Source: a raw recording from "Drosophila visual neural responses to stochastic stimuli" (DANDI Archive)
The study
The authors alter ion channel expression in single cell types of the fly's motion-detection circuit and ask how the timing of excitatory and inhibitory inputs relates to the speed tuning of the direction-selective cells T4 (light edges) and T5 (dark edges).

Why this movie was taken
It is one recording of many, collected to compare T4/T5 responses between manipulated and control flies. By its label this is a genetic control (female, CT1 driver, no manipulation). T4 and T5 in the optic lobe of a living fly express GCaMP6f (brighter when calcium rises; 930 nm excitation). Left panel: fluorescence, fixed contrast. Right panel: dF/F against each pixel's 25th percentile in this clip, -38.9% (black) to +425.2% (white). The session included isolated bars, but the stimulus during this clip is not stored. Clip: 0 to 59.69 s, 195 frames, each averaging 4 raw frames (first 780 of 12762), at the stated 13 Hz (a series header says 3 Hz, taken as an error). Stored frames appear already motion-corrected; black margins and jumps can remain, and 4 shifted raw frames were moved back. Stripes or uniform flicker are probably stray stimulus light. Lightly smoothed, enlarged 2x; no scale; orientation uncertain. Not chosen for content; may be uneventful.

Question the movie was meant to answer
Does T4/T5 calcium fluorescence change during the clip, and if so where, when and for how long?

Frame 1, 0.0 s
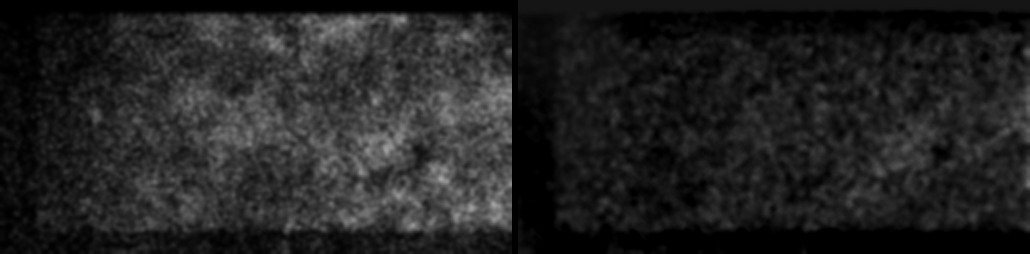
T4 and T5 neurons turn local light changes into a signal for motion direction. T4 dendrites in the medulla collect inputs about light edges, and T5 dendrites in the lobula collect inputs about dark edges. From other work, excitation and inhibition reach each dendrite from neighbouring points in visual space with different delays, so a preferred-direction edge depolarises the cell, opens voltage-gated calcium channels and raises calcium. The axons then sort into four lobula plate layers, one per cardinal direction (PMC7069908). CT1 is a large amacrine cell, GABAergic by its markers, that contacts both types (PMC6338461); here its driver is present but nothing is manipulated, so this fly should show the normal timing against which altered channels are judged.

At the start a few T4/T5 groups already seem to carry raised calcium. GCaMP6f fluorescence is dim and mottled, as expected from many fine neurites packed together, probably axon terminals in the lobula plate, though the frame does not show layers clearly enough to confirm this. A patch on the side far from the poorly labelled tissue and a band reaching the far edge of the field stand above their own baselines, by roughly half or more, while most other neurites do not. The tissue was displaced during this frame, so fine terminals are blurred and these values are rough. Whether a stimulus is on is unknown.

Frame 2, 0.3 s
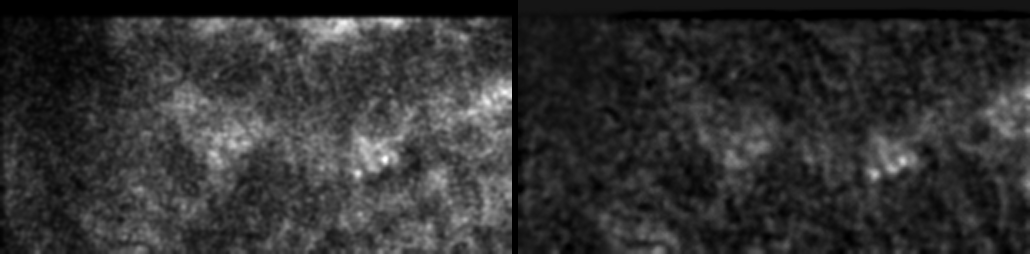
A few groups of T4/T5 neurites now stand out with raised calcium while most of the population rises much less. GCaMP6f is brightest in a compact cluster with a short row of bead-like spots, perhaps neighbouring axon terminals, where dF/F averages about 170%. A broader patch nearer the poorly labelled tissue and a band at the far edge of the field rise by about 120%. Local activation fits the circuit: each cell views a small part of visual space, so a passing edge should depolarise only a few neighbours at a time, and GCaMP6f can report that within about 0.3 s.

The far cluster and band were already raised at the start, so this is probably one continuing response seen more clearly. Tissue movement still matters, because the image margins moved between these frames and the neurites now look sharper, which would make the rise look more abrupt than it was. If the cluster fades while the surrounding neurites stay sharp, a calcium transient becomes more likely.

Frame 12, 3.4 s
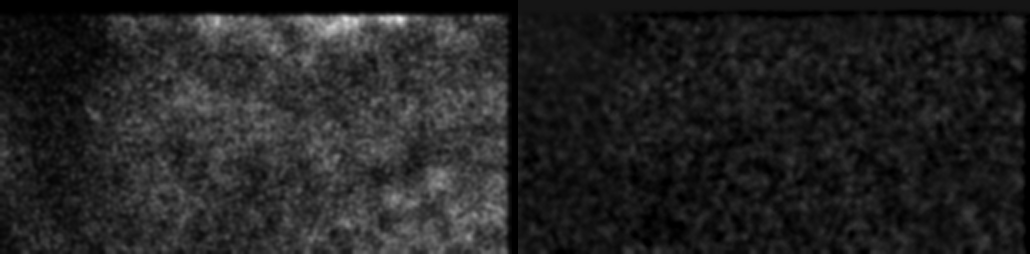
The active T4/T5 neurites return to low calcium, and by 3.4 s the population is near its resting level for this clip, with dF/F low and uniform. The bead-like cluster loses more than half of its signal by 0.9 s, while the broader patch near the poorly labelled tissue fades over about two seconds and the band at the far edge of the field falls mainly between 0.6 and 1.5 s. Neurites along the upper tissue border stay bright but show little dF/F, so they probably have dense or strong labelling rather than high calcium.

This selective fading favours a calcium transient over general dimming. Probably the depolarising input ended, the calcium channels closed, and pumps and buffers cleared the calcium; GCaMP6f decays in a few hundred milliseconds, so the slower patch may reflect lingering input or cells active at different times. Movement in depth could still have contributed, especially to the loss of the sharp beads, but the sideways margin shift comes after the cluster has faded and cannot explain it. Which stimulus, if any, drove the transient is unknown.

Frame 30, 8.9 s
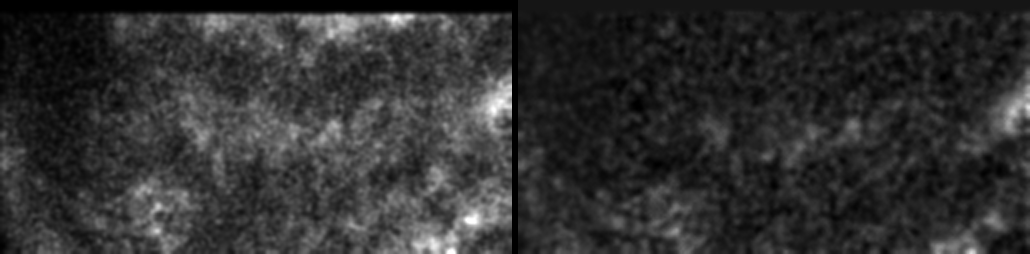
T4/T5 neurites stay near low calcium until about 7.1 s, then separate groups activate one after another. A patch beside the poorly labelled tissue brightens first, at 8.0 s. By 8.9 s it has dimmed and become more diffuse, while groups on the far side of the neuropil rise strongly, with dF/F reaching several-fold at the edge of the field. A faint band of neurites between them rises slightly too.

This order suits a retinotopic array in which each cell is depolarised only when contrast changes in its own small part of visual space. A moving edge could produce it, but so could separate bars or terminals in different direction layers, and sampling is too sparse to trace a path.

Neurites along the upper border keep their brightness with little dF/F, supporting the view that they are densely labelled and arguing against general brightening. The few-pixel margin shift is already present at 6.2 s, without these patches, so sideways movement is an unlikely cause; local movement in depth remains possible.

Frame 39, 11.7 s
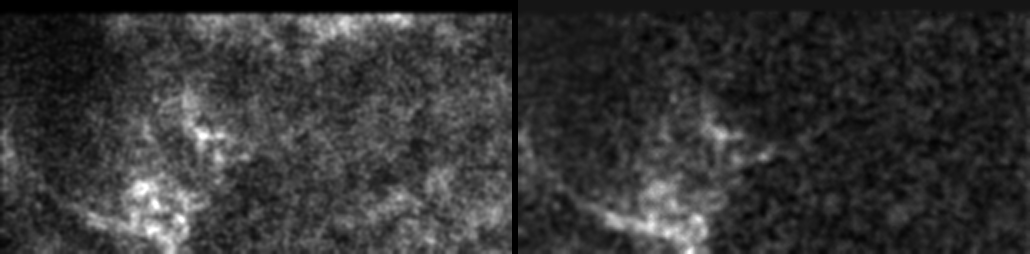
T4/T5 activity shifts from the far side of the neuropil to the neurites beside the poorly labelled tissue. The far groups peak near 9.2 s and fade over about 0.6–1.3 s, with the far-edge group near baseline by 10.5 s, roughly as fast as GCaMP6f can report calcium clearance once input ends. Meanwhile a small branched structure beside the near neurites, probably the arbor of one or a few axons, strengthens at 9.8–10.2 s and stays active through 11.4 s, probably because its input is prolonged or repeated.

The near patch that lit up at 8.0 s never fell back to rest: it stayed roughly 60–90% above baseline, with a small bump at 10.2 s. By 11.7 s it rises abruptly again, to about 200% within 0.3 s, together with the branched arbor and a thin curved process along the tissue border. That process may be an axon bundle serving the same cells. A new rise on top of standing activity suggests a second input to that part of the visual map, although the stimulus is unknown and the lingering arbor does not fit a simple steady sweep.

The upper border neurites change little, which argues against general brightening, but local movement in depth could have sharpened the patch.

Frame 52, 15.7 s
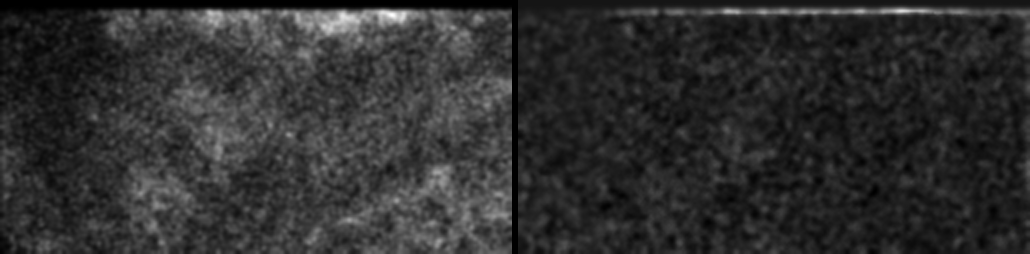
T4/T5 activity sweeps in order from the neurites beside the poorly labelled tissue to the far side of the neuropil within about two seconds, then the population returns to low calcium. The near patch leads at 11.7 s; the arbor, curved process and a patch beyond the dim tissue peak at 12.0 s. Mid-neuropil and nearby lower-border neurites peak at 12.3 s, a very bright compact group farther along the lower border at 12.9 s, and the far edge at 13.5 s. Each sweep site beyond the arbor loses half its signal in about 0.4 s or less, so the active zone moves on with decay behind it.

This is the pattern expected if contrast crosses the retinotopic map. The activity at 8.0–9.2 s was different: it jumped from near to far with only a weak rise between.

The branched arbor fades much more slowly, halving in about 1.7 s, so its cells probably receive sustained or repeated input, or clear calcium slowly. By 15.7 s only a trace remains there. An equal rise in background across the field, including poorly labelled tissue, remains after the sweep; it is probably stray light from a brighter display, not calcium, and would fit a light edge acting through T4.

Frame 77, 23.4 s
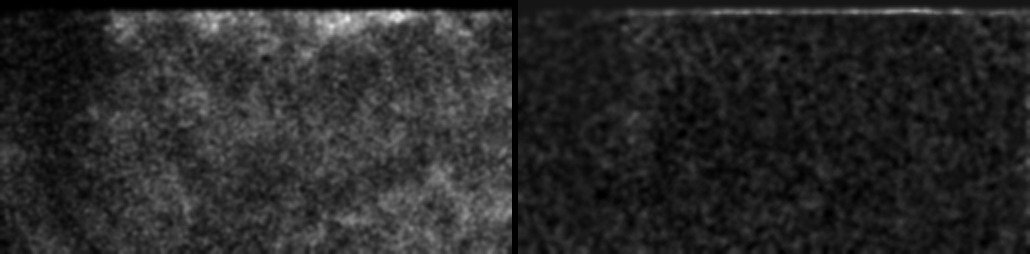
T4/T5 neurons stay near low calcium for almost eight seconds, with no compact group of terminals lighting up. The last trace of raised GCaMP6f signal in the branched arbor merges into the background by about 17.5 s, so its calcium is probably cleared by then. A faint rise beside the poorly labelled tissue at 23.4 s is too close to the pixel noise to call a response, though this border was the first to activate in both earlier episodes.

The quiet suggests that the earlier transients were driven by input rather than by ongoing spontaneous activity. From other work, T4 responds preferentially to moving light edges and T5 to moving dark edges (PMC7069908), so an unchanging scene, or motion outside these cells' receptive fields, could explain the pause. The whole field stays slightly brighter than in the first quiet period, by an equal amount in labelled and poorly labelled tissue, then begins to dim from about 21 s. That is probably stray display light rather than resting calcium: the screen stays bright and steady, evoking no response, before it starts to darken. The densely labelled upper neurites remain bright throughout, so signal loss is unlikely to explain the pause.

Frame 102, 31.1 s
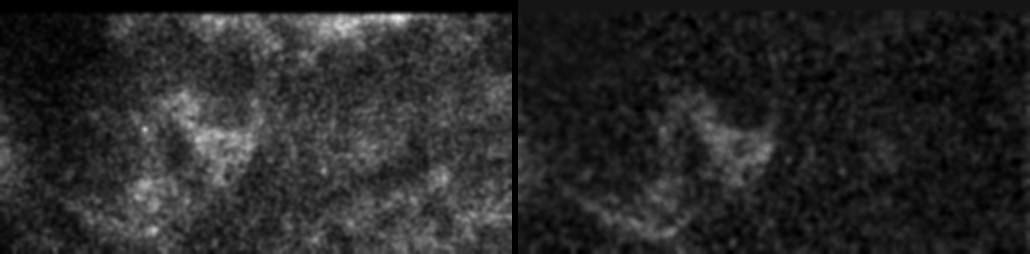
T4/T5 neurons leave their quiet period with a weak sweep from the neurites beside the poorly labelled tissue to the far side. A small group between that tissue and the upper border rises first, at 23.7 s, then the near neurites by about 50% at 24.0 s, mid-neuropil at 24.6 s, and a compact lower-border spot, very bright, at 25.2 s; a far-edge site follows by 26.5 s. The small upper group rises again at 26.2 s. Sequential recruitment suggests contrast crossing the retinotopic map, as at 11.7–13.5 s. The uniform background falls as this happens, so a dark edge acting through T5 is the likely cause.

A stronger and different response follows. The branched arbor beside the poorly labelled tissue rises from 27.7 s, peaks near 29 s at about 175%, and is still raised by about 110% at 31.1 s. The patch below it and the curved border process join by 30.2 s. The bright part within the arbor shifts a little, but the response stays in place and does not spread across the neuropil, so prolonged local input explains it better than a passing edge. Steady upper neurites argue against general brightening; local depth movement remains possible.

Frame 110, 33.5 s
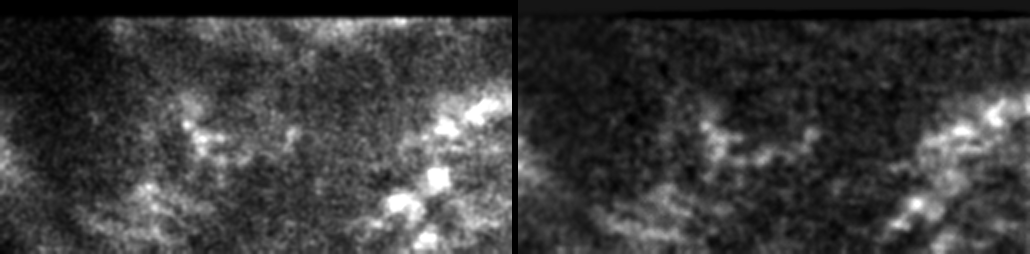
T4/T5 neurons now begin their strongest activation since the quiet period, and its leading part starts at the far edge of the neuropil. The near arbor and the patch below it weaken at 31.4 s, then rise again to about 150% by 32.3–32.6 s with the curved border process. The near cells have therefore received renewed or repeated input in place.

A faint oblique band between mid-neuropil and the far side appears at 32.3 s, and the far edge rises from 32.6 s, almost together with the near cells. Between 33.2 and 33.5 s the far edge peaks and the neighbouring chain of bead-like spots, probably axon terminals, brightens strongly, so activity is now spreading inward from the far edge. The near arbor has thinned, with a short row of spots extending into mid-neuropil.

Near and far cells rise together here, which a single edge travelling from near to far would not produce; inputs at two places, or terminals in different direction layers sharing a stimulus, remain possible. The upper neurites rise by only about a quarter, arguing against a large general rise; depth movement may sharpen the beads.

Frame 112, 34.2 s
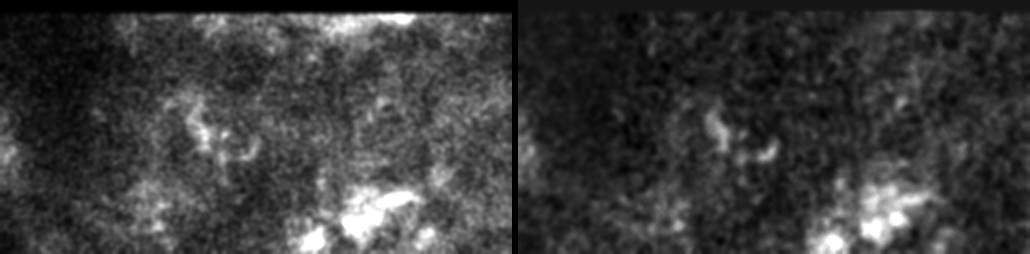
T4/T5 activity sweeps along the chain of far-side terminals within about 0.6 s, so calcium rises in one group as its neighbour clears it. At 33.8 s the terminals near the field edge have lost half their signal while those near the lower border brighten sharply, to more than 200%. By 34.2 s the edge group is fading toward baseline, the strong group has begun to dim, and another has lit up farther along the lower border, toward mid-neuropil.

The chain is recruited in sequence, as expected if a contrast edge crosses neighbouring receptive fields, and the direction is far to near, opposite to the sweeps that began at 11.7 and 23.7 s. From other work, opposite directions of motion excite different T4/T5 subtypes that end in different lobula plate layers (PMC7069908), so partly different terminals may be carrying this signal.

The mid-neuropil row loses its far end and keeps nearer spots, while the near neurites stay active and the curved process weakens. The image shifts by only a few pixels, too little to explain this travel, though depth movement could alter individual spots.

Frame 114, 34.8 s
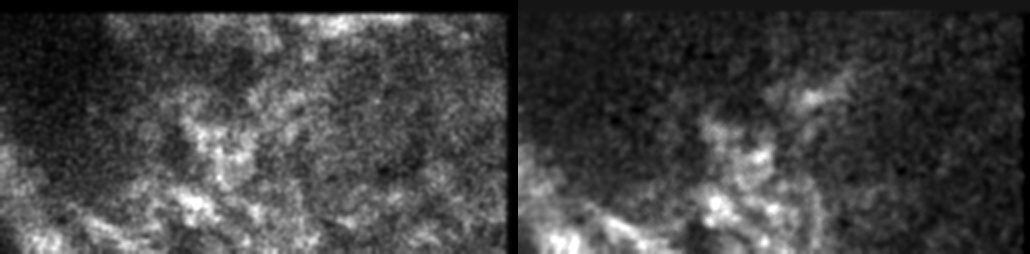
T4/T5 activity continues across the neuropil and reaches the neurites beside the poorly labelled tissue, while the far side falls close to baseline. At 34.5 s the strong far-side group has dimmed and its neighbour along the lower border peaks; by 34.8 s that neighbour has lost about half its signal as the next group, nearer the dim tissue, reaches about 300%. Calcium is then high in a broad set of near neurites, the border process, a patch beyond the dim tissue and a band deeper in mid-neuropil.

This extends the far-to-near sequence since 33.2 s. An edge moving the opposite way to the earlier sweeps would depolarise neighbouring retinotopic cells in this order. Mid-neuropil and lower-border cells at the same distance from the dim tissue rise within about 0.3 s of each other, so they may be terminals in different layers viewing similar positions, though layers remain unresolved.

The lower group's signal halves in about 0.2–0.3 s, near the limit of what GCaMP6f can follow, so its input probably ended abruptly. The upper neurites rise by only about a third, arguing against a large general brightening.

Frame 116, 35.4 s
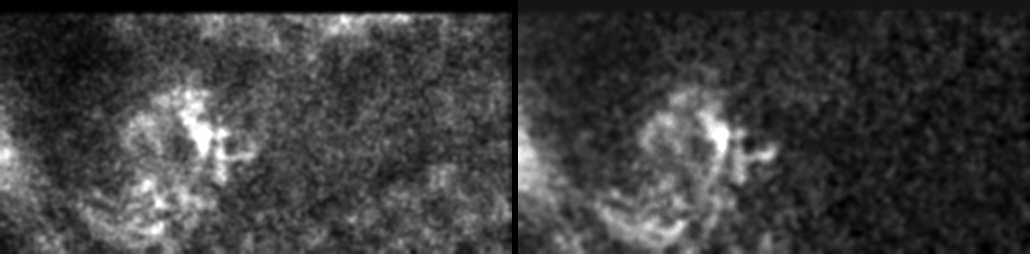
T4/T5 activity keeps travelling in the far-to-near direction and concentrates beside the poorly labelled tissue, as the far side and mid-neuropil return to low calcium. By 35.1 s the mid-neuropil band has faded, while an elongated near group rises several-fold together with a forked, beaded process joined to it; this is the branched arbor that was active at 10–15 s and again from 28 s. The strongest relative rise of all is in a patch beyond the dim tissue. By 35.4 s the cluster below has begun to dim, the arbor remains bright with its fork sharply outlined, and weaker activity forms a loop of neurites still closer to the dim tissue. Some tissue I called poorly labelled therefore probably contains T4/T5 neurites that are simply dim at rest.

This advancing front, with decay behind it, fits a contrast edge recruiting neighbouring retinotopic cells. The uniform background rises over these seconds, so a light edge acting through T4 is likely. The curved border process peaks at 35.1 s, then becomes diffuse. The abrupt change in fine shapes could partly reflect depth movement, but the steady upper neurites argue against general brightening.

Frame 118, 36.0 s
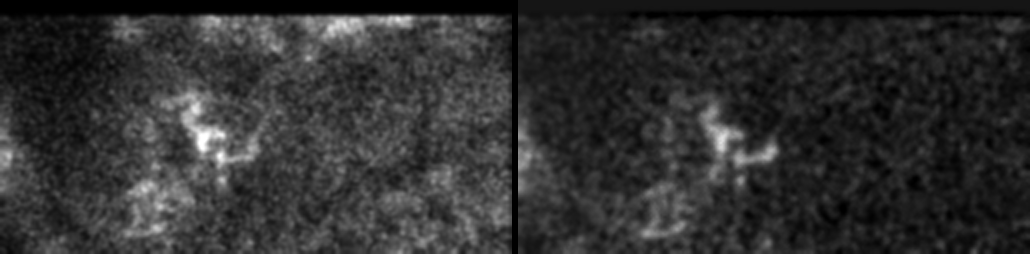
The T4/T5 response is now ending: calcium falls in the near neurites and no new group lights up ahead of them. By 35.7 s the loop closest to the dim tissue has nearly vanished, and the lower cluster and border process have dimmed sharply, fading further by 36.0 s. The far-to-near spread therefore ends here, probably because the edge stopped or left these cells' receptive fields.

The branched arbor outlasts its neighbours, still well above baseline at 36.0 s at about two thirds of its level at 35.4 s. It looks like one continuous structure, perhaps a single arbor or a few overlapping axons. The patch beyond the dim tissue also remains strongly active, though at about half its level at 35.4 s. Their persistence could reflect a higher calcium peak that takes longer to clear, or lingering input.

A small image shift coincides with the drop at 35.7 s, so depth movement may exaggerate the loop's rapid loss, but the sharp fork and steady upper neurites argue against general defocus.

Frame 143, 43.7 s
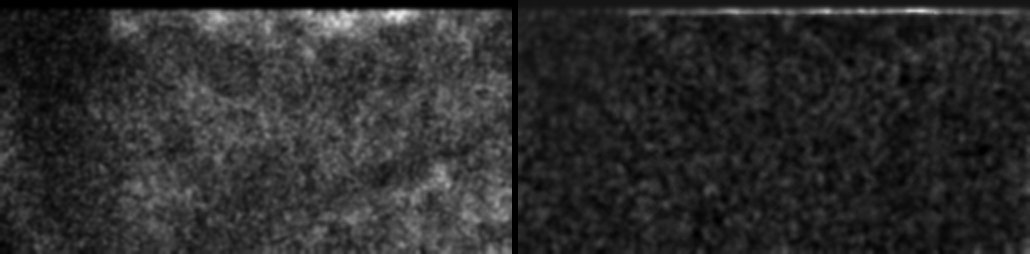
T4/T5 neurites clear the last of their calcium and return to rest, with no new compact group lighting up after 36.0 s. The branched arbor fades slowly: it remains clear at 37.2 s, shrinks to its main branch and one tip by 38.5 s, and is nearly gone at 40.0 s. The cluster below it fades over the same period. The patch beyond the dim tissue goes more slowly still, with a faint trace until about 43 s.

The arbor's signal halves in about 1.8 s, while far and lower-border terminals in the preceding sweep halved in 0.2–0.4 s. The same indicator reports both, so its kinetics cannot explain the difference; these cells probably receive lingering input or clear a large calcium load slowly, as the same arbor did after 12.0 s. Depth movement may have blurred the fork by 38.5 s, but the neighbouring neurites stay in place.

The field remains uniformly brighter than in the first quiet period, including where label is sparse, so this is probably stray light from a bright, steady display rather than raised resting calcium. The cells therefore rest again while the screen is steady, which supports activity driven by visual change.

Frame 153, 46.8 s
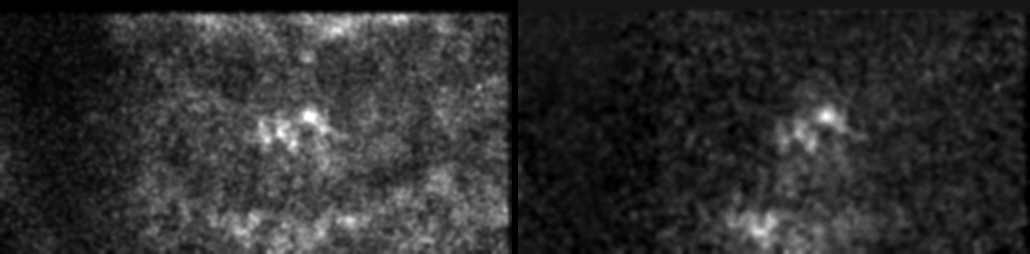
T4/T5 neurons leave their rest abruptly, and activity again travels from the far side toward mid-neuropil. The population is near baseline until 45.2 s, and far-side neurites begin to rise at 45.5 s. By 45.8 s two neighbouring far-side groups have raised their calcium severalfold, on either side of a dim oblique gap. By 46.2 s the upper group has dimmed while a bead-like cluster farther along the lower border is very bright. By 46.8 s that cluster has dimmed and the active sites are nearer still: a mid-neuropil cluster and a lower-border cluster.

Sequential recruitment with decay behind it fits a contrast edge crossing neighbouring receptive fields, at a pace similar to the passage from 33.2 s and in the same direction. The upper and lower tracks advance together to within about 0.4 s, which is consistent with terminals in different layers sharing a retinotopic map, though layers remain unresolved.

No near group is active beforehand, unlike at 33.2 s, so the sweep does not depend on earlier near activity. The upper neurites stay steady, and the few-pixel image shift cannot explain this travel.

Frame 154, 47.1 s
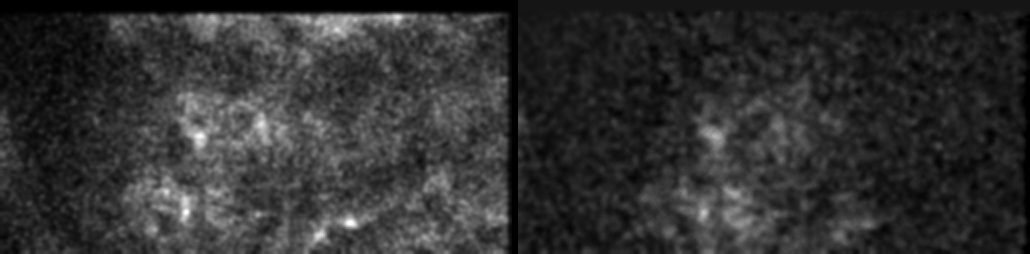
T4/T5 activity advances again toward the poorly labelled tissue along both tracks. In mid-neuropil, the strong cluster loses more than half of its calcium signal within 0.3 s, leaving a diffuse trace, while a compact spot nearer the dim tissue rises; it lies on the branched arbor, which now responds to this sweep as well. Along the lower border, the bright site also gives way to smaller patches slightly nearer and deeper. This continues the sequence of neighbours being recruited as those behind decay, as expected if a contrast edge crosses adjoining receptive fields.

The two tracks are now about level, the upper one having caught up from a slight lag in the middle of the neuropil. That could reflect receptive fields that are slightly offset, or layers with different delays. The new peaks are weaker than in the passage from 33.2 s, where the arbor reached more than twice this level, so these cells probably receive weaker drive from this stimulus. Far-side lower neurites look sharper with little dF/F, so depth movement may contribute to the mid-neuropil cluster's rapid loss.

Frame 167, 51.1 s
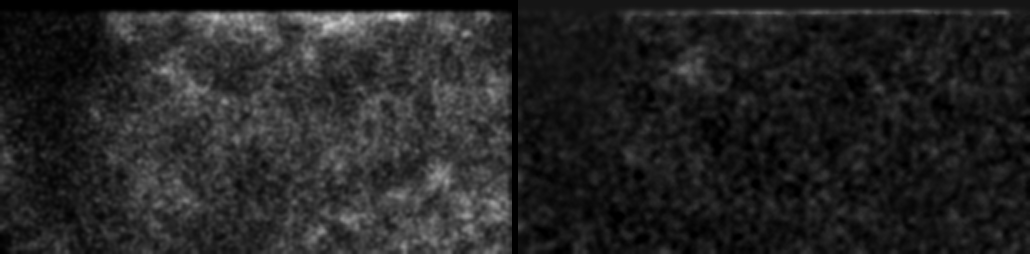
The T4/T5 sweep reaches its end, and most of the population returns to low calcium. The arbor and the patch below it fade from 47.1–47.4 s. Ahead of them, a small group between the dim tissue and the upper border rises at 47.4–47.7 s to about 75%, and a patch beyond the dim tissue rises by 47.7 s, so the spread carries on a little farther before it stops. A small mid-neuropil patch, behind the front, is weakly active at 47.7 s and nearly gone by 48.3 s, so it does not end as one clean line. Lower-border neurites keep a faint, diffuse signal until about 49.2 s.

The uniform background falls between about 46 and 50 s, so the display probably darkened, and this sweep is likely to be a T5 response to a dark edge. The arbor fades faster here than after 36 s, halving in about 0.7 s.

The small upper group never quite returns to rest: it stays near half its first peak, rises again to about 90% at 50.2–50.5 s and is weaker by 51.1 s. A small image shift begins around then, so depth movement could contribute to this second rise. It was also active at 23.7 and 26.2 s, during the earlier dimming.

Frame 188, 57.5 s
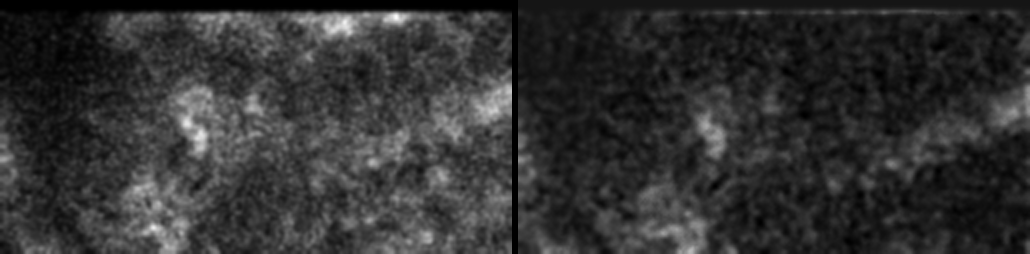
T4/T5 neurons rest for about four more seconds, then calcium rises within about a second in groups at both ends of the neuropil. The small group near the dim tissue is at baseline by 51.7–52.3 s although the image shift persists, so that shift probably did not create its signal. The population stays quiet through 56.3 s. The near lower-border neurites rise faintly at 56.6 s and reach about 110% by 57.2 s, joined by the branched arbor and a patch beyond the dim tissue. Only then, between 57.2 and 57.5 s, does an oblique band from mid-neuropil to the far edge light up, along its whole length at once.

This near-then-far jump is like the one at 8.0–9.2 s and unlike the step-by-step sweeps. An edge lying along the oblique band, separate bars, or two groups of cells with different receptive fields could explain it. The oblique band may be terminals sharing a layer, though layers remain unresolved. The upper neurites show little dF/F, arguing against general brightening, but finer detail at 57.5 s means depth movement may contribute.

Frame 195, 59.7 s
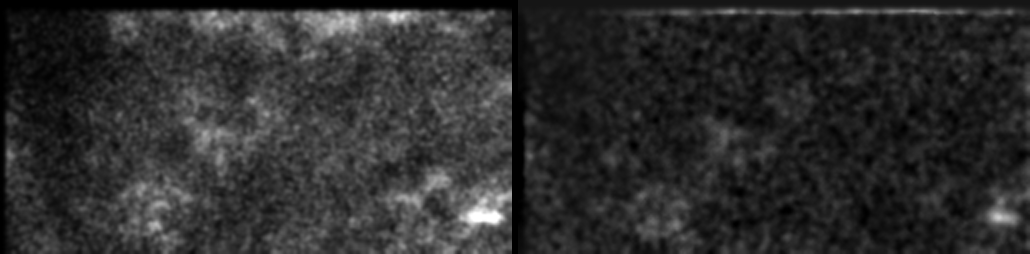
T4/T5 activity concentrates on the far side of the neuropil, then mostly clears as the clip ends. The oblique band is strongest along its middle at 57.8 s, while its far end rises severalfold and peaks at 58.2 s; the middle fades from then, so within the band calcium shifts toward the edge of the field over about 0.4 s. Across the dim oblique gap, lower far-side terminals follow, peaking at 58.2–58.5 s as the upper group declines.

Near neurites, then far upper, then far lower terminals also responded at 8.0–9.5 s, so the same sites are reused in the same order, probably because a similar stimulus returned. The lag across the gap may reflect layers with different receptive fields or delays. The uniform background is rising again, so a brightening display, acting through T4, is likely.

By 59.1 s the upper group has lost four fifths of its peak signal. A compact lower spot lasts to 59.7 s, probably from a larger calcium load or lingering input; its dip at 59.4 s may be depth movement. The near arbor fades slowly, still about 60% above baseline at the end, and the steady upper neurites argue against signal loss.

